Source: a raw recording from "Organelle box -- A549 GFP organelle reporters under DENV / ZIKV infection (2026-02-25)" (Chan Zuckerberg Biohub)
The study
Live A549 human lung adenocarcinoma cells, each well carrying one GFP-tagged organelle marker, were imaged in 3D on a spinning-disk confocal in dengue-infected, Zika-infected and two uninfected wells. The collection allows organelle markers and cell appearance to be compared across conditions over time.

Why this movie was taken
It is one of 9 fields from the dengue well (C4) with this marker; the comparison fields are Zika (D4) and uninfected (A4, B4). It was not chosen for what it shows and may be uneventful. Left panel: GFP-tagged ATP1B3, a plasma membrane marker, as a maximum projection that may not span the whole cell depth, shown at gamma 0.7 with fixed contrast; the brightest parts can saturate. Right panel: label-free phase of the same field, one plane, reconstructed from brightfield. Scale 0.352 µm per pixel. There are only 4 frames, at 0, 6, 12 and 18 h after the first; filming began a few hours after virus was added, exact delay and dose not given. No channel reports which cells are infected. Cells can move, divide or detach unseen between frames. Bleaching, drift and focus are uncorrected. Fields of one well may overlap and are not independent replicates.

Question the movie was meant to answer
Do the ATP1B3 signal, cell shape, cell number or phase texture change over 18 h in the dengue well, and does any change differ from the uninfected wells?

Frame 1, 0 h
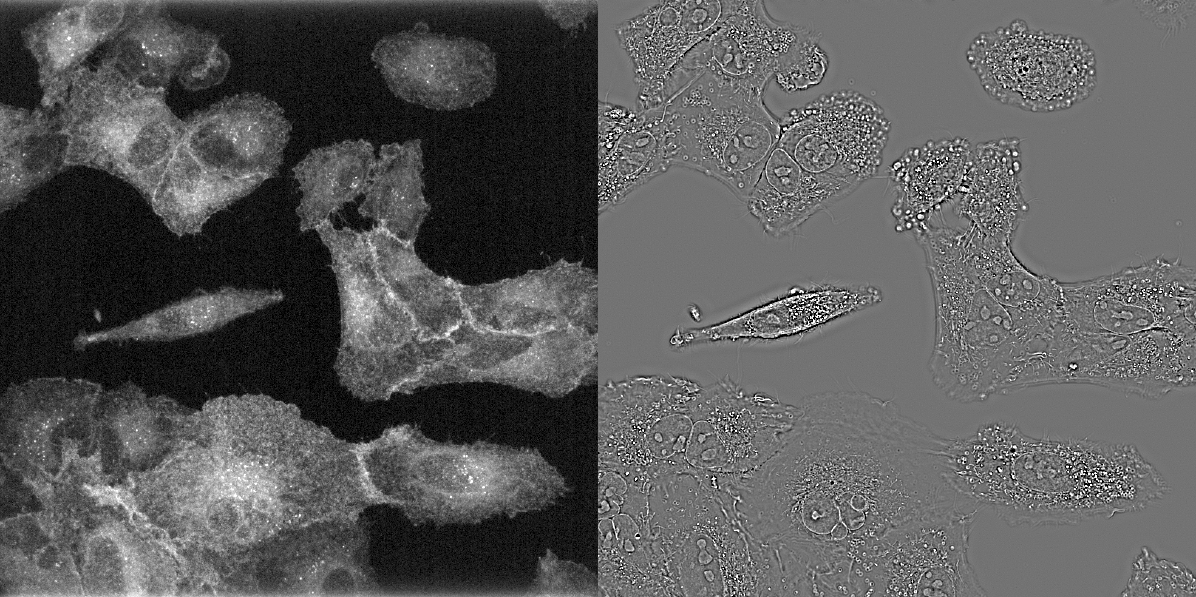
These A549 lung epithelial cells carry GFP on ATP1B3, the β3 subunit of the Na⁺/K⁺-ATPase. In other work, β subunits help the catalytic α subunit fold and only assembled αβ pumps leave the ER [PMC8192048]; the pump then keeps cytosolic sodium low and potassium high, which supports cell volume and membrane potential. Dengue enters by endocytosis and replicates on remodelled ER, so the experiment asks whether infection alters pump delivery, cell contacts, shape or survival.

At this first time point, a few hours after virus was added, the cells are mostly well spread and attached, in islands with a few loners, including one spindle-shaped cell. ATP1B3 covers their surfaces and is strongest along cell-cell borders, where two membranes meet and stand vertically, so brightness there need not mean enrichment. Perinuclear haze and puncta are probably pump in the ER, Golgi and endosomes, though the projection also adds overlying surface membrane. One very large, flat cell holds several unequal nuclei, probably from earlier faulty division.

Phase shows nuclei with nucleoli and many cytoplasmic granules. Several cells, including the isolated rounded one, have beaded rims of small blebs. In other cells, rounding leaves excess membrane that is stored in such bleb-like protrusions [PMC4807848], so these cells may simply be poorly spread, perhaps after division. Uninfected wells carry beaded cells at the same time point, so beading is no sign of dengue. Without an infection reporter this is the baseline.

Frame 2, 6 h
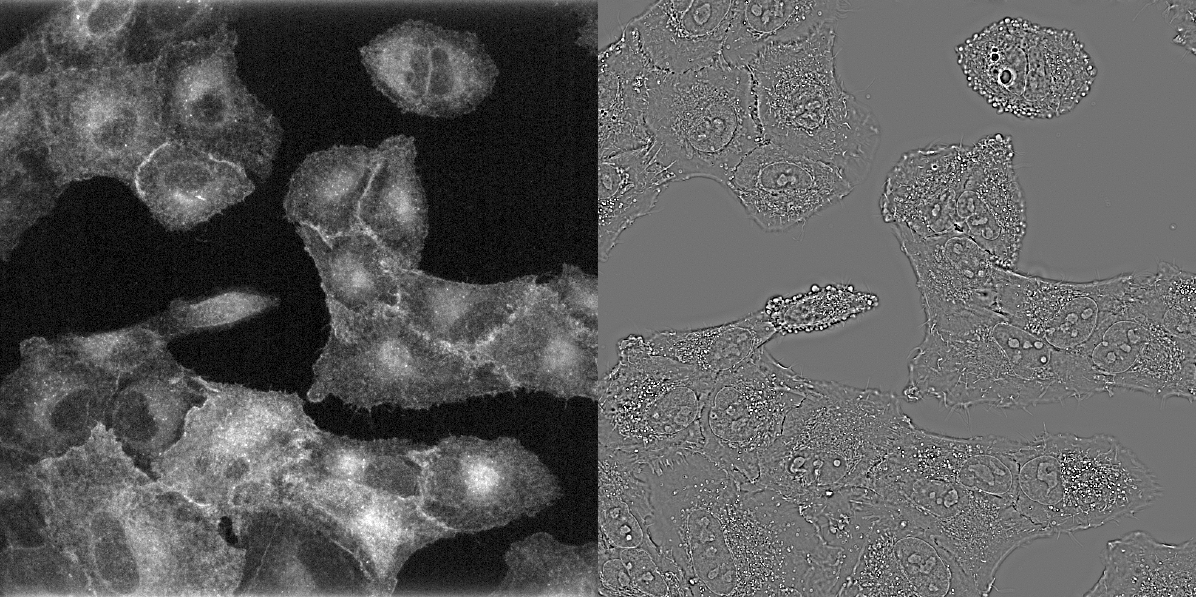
The cells stay attached and keep crawling, spreading, dividing and remaking contacts, with no obvious death. The two beaded cells atop the central island have flattened against each other, closed the gap beneath them and formed a sharp ATP1B3-lined border; one keeps a few beads at its free edge. The beaded cell of the upper island has lost its rim, so beading looks reversible here and is weak evidence of lasting damage. The spindle cell goes the other way: it is shorter, newly beaded and touches a flat cell at the edge of the lower island, which could be a daughter or a migrant. The isolated cell now has a membrane line between two flattened nuclear shadows, so it probably divided unseen. At the free end of the lower island, the single granular cell of 0 h has been replaced by neighbours with nuclei facing each other across a new ATP1B3-lined border, probably another division. The large multinucleate cell has a smaller footprint, crowded by these neighbours.

Many cells now concentrate ATP1B3 in one diffuse patch beside the nucleus, and the brightest puncta are fewer. This may be pump in Golgi or recycling endosomes, or thicker cell bodies; fine ATP1B3 texture is as sharp as before, so defocus is an unlikely cause. Dengue remodels perinuclear ER in other work, but uninfected cells show similar patches at this time, so they do not point to infection. Borders remain labelled.

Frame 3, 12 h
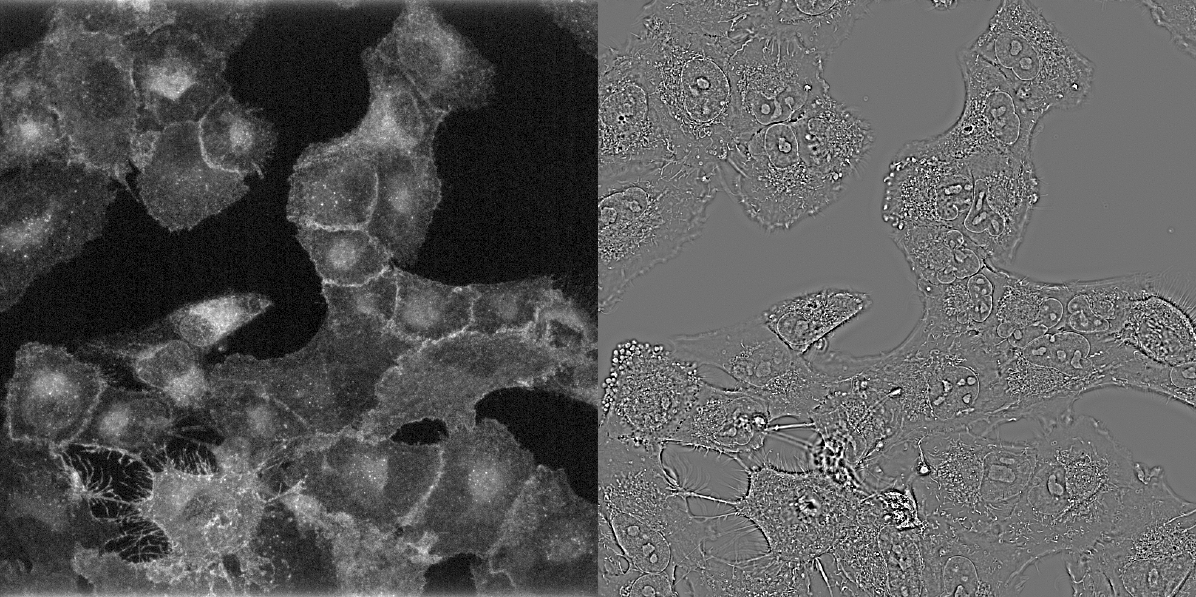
The cells spread to join islands in some places and pull apart in others, while ATP1B3 dims across most of them. Mean signal per cell-covered area falls by about a quarter in this interval, with borders and fine texture still crisp, so defocus does not readily explain it. Less pump synthesis, more turnover, bleaching or a different projected depth remain possible.

The two cells of the formerly isolated pair have flattened, lost their beaded rims and joined the central island, which supports the earlier reading of an unseen division. A broad, thin cell sheet now bridges the central and lower islands.

Within the lower island, one cell has withdrawn where the multinucleate cell lay, opening gaps crossed by ATP1B3-lined threads. These are probably retraction fibres, membrane tethers left at old adhesions as actomyosin pulls the edge in. It shows no clear nuclear outline in phase, so it may be rounding for mitosis; in other work, cells rounding for division stay tethered by such fibres [PMC7614879]. Tension or damage are alternatives, and uninfected cells also retract this way. Dark, coarsely granular clusters beside it are the first likely remnants of dying cells.

The former spindle cell has lost its beads but keeps strong ATP1B3 beside its nucleus. A lower-island cell has gained a beaded rim, and one of the pair atop the central island has beaded again. Puncta stand out more because the signal around them has dimmed; they are not brighter than before.

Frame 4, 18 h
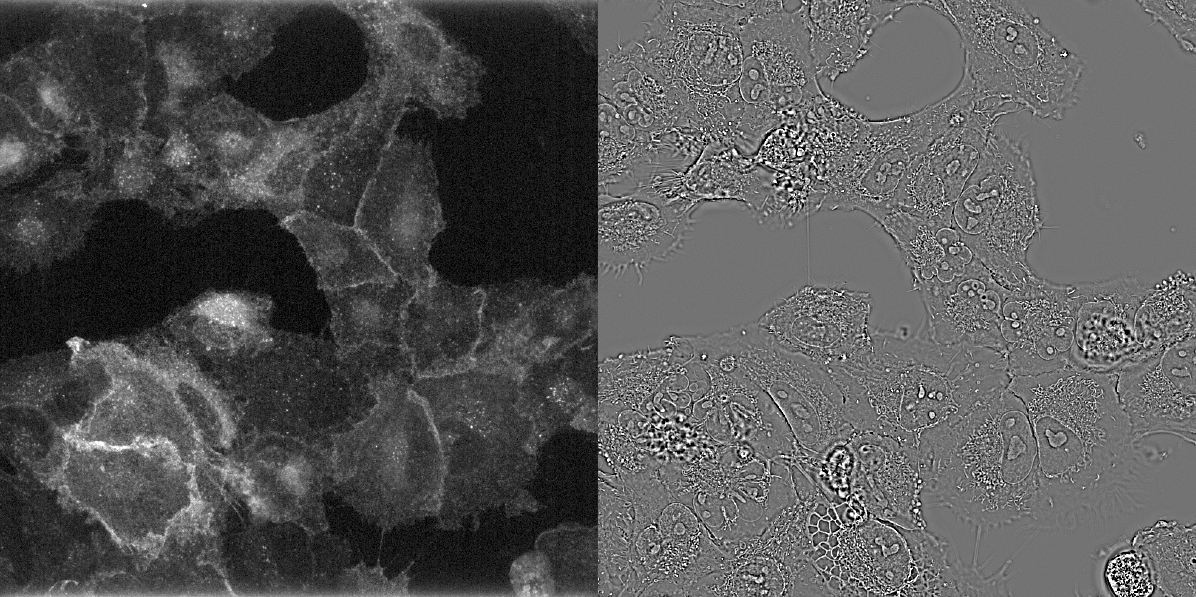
Cells are dying within the sheet, most probably, while ATP1B3 keeps fading and the sheet stops gaining ground. The upper-left and central islands have met across open substrate, enclosing a rounded hole, and the torn part of the lower island is covered again, yet total cell cover hardly changes in this interval (about 71 to 72% of the field). The retraction-fibre fringe is mostly gone, so the 12 h withdrawal caused no lasting gap. Two ATP1B3-rich cells with a bright shared ridge now lie there, above or beside clusters of small, unequal, nucleus-like compartments. This would fit a faulty division of the retracted cell, though respreading or replacement by neighbours is possible, and the ridges may be overlapping or ruffled membranes.

In phase, compact, coarsely granular bodies now sit among or on cells of every island and are more extensive than at 12 h. They suggest dying cells or their remnants, though some could be mitotic. One lies close to where a cell had drawn in its edges on the central island at 12 h. A lower-island cell contains or underlies a honeycomb of large compartments, perhaps vacuoles or packed blebs.

Mean ATP1B3 falls by another fifth, now about 44% below 0 h, across most of the sheet but not in the covered tear. The former spindle cell keeps its patch beside the nucleus, which favours a persistent internal pool or local thickness. Uninfected fields filmed the same way stay within about 8% of their starting signal, so bleaching alone is an unlikely cause. The loss may reflect infection, since dengue represses host translation in other work [PMC5225315], but nothing here marks infected cells.

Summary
These A549 cells form a motile, growing epithelial sheet. In other work, β subunits such as ATP1B3 help the Na⁺/K⁺-ATPase fold and reach the surface, where the pump maintains ion gradients and cell volume. Here ATP1B3 marks cell surfaces, borders and a probable internal pool throughout, but fades strongly after 6 h.

At 0 h the cells form separate islands with a few loners, several with beaded rims. By 6 h two beaded cells have flattened into a shared border, the spindle cell has beaded and met the lower island, and at least two cells have probably divided. By 12 h the isolated pair has joined the central island, which a thin sheet links to the lower one, and a lower-island cell has pulled away, leaving probable retraction fibres, with the first granular remnants beside it. By 18 h that gap is covered and the upper-left and central islands have met around a hole. Granular bodies have spread, suggesting that some cells are dying while most stay attached.

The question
Yes for change, partly for difference. Mean ATP1B3 per cell-covered area falls by about 44% over 18 h, nearly all after 6 h. Two other dengue fields fall by 43% and 16%, while three fields from the two uninfected wells change by only -8 to +6%. Bleaching or spreading alone is therefore unlikely, as the uninfected sheets spread more without dimming. Cover rises from about 55 to 72% here, stalling after 12 h, against 43-49 to 67-84% and still rising in the uninfected fields; single-cell counts were not made. Coarse granular bodies become more extensive at 18 h here than in the uninfected fields, where one blebbed body and a rounded pair were seen. Honeycomb vacuole-like cells appear in this and one other dengue field but in none of the three uninfected ones. Beaded rims, retraction fibres and perinuclear patches occur in uninfected wells too. With one dengue well, possible overlap of fields and no infection reporter, these differences fit a dengue effect but do not prove one.

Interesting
1. ATP1B3 fades while the cells stay spread and in contact. Dengue represses host translation in other work [PMC5225315], so the pump may not be replaced as it turns over; faster degradation, a general loss of GFP or a well effect are alternatives. The dimming is secure in this field, its cause is not. Cell-by-cell comparison with NS3 or dsRNA staining, endogenous ATP1B3 and a second GFP marker would separate these.

2. Beaded rims come and go: cells beaded at 0 h flatten by 6-12 h, one of them beads again by 12 h, and others bead later. The beads may be blebs storing membrane in poorly spread or newly divided cells. Reversal is fairly secure, the mechanism is not. Minute-scale imaging with an actin marker and myosin inhibition would test it.

3. At 18 h a honeycomb of large compartments lies beside a compact granular body, without a clear matching ATP1B3 outline, and similar vacuole-like cells lie beside such a body in another dengue field. This could be vacuolation in dying cells, engulfed remnants or packed blebs. Confidence in the structure is moderate, in a link to infection low. LAMP1 and dextran labelling, a death dye, infection staining and faster imaging would help.

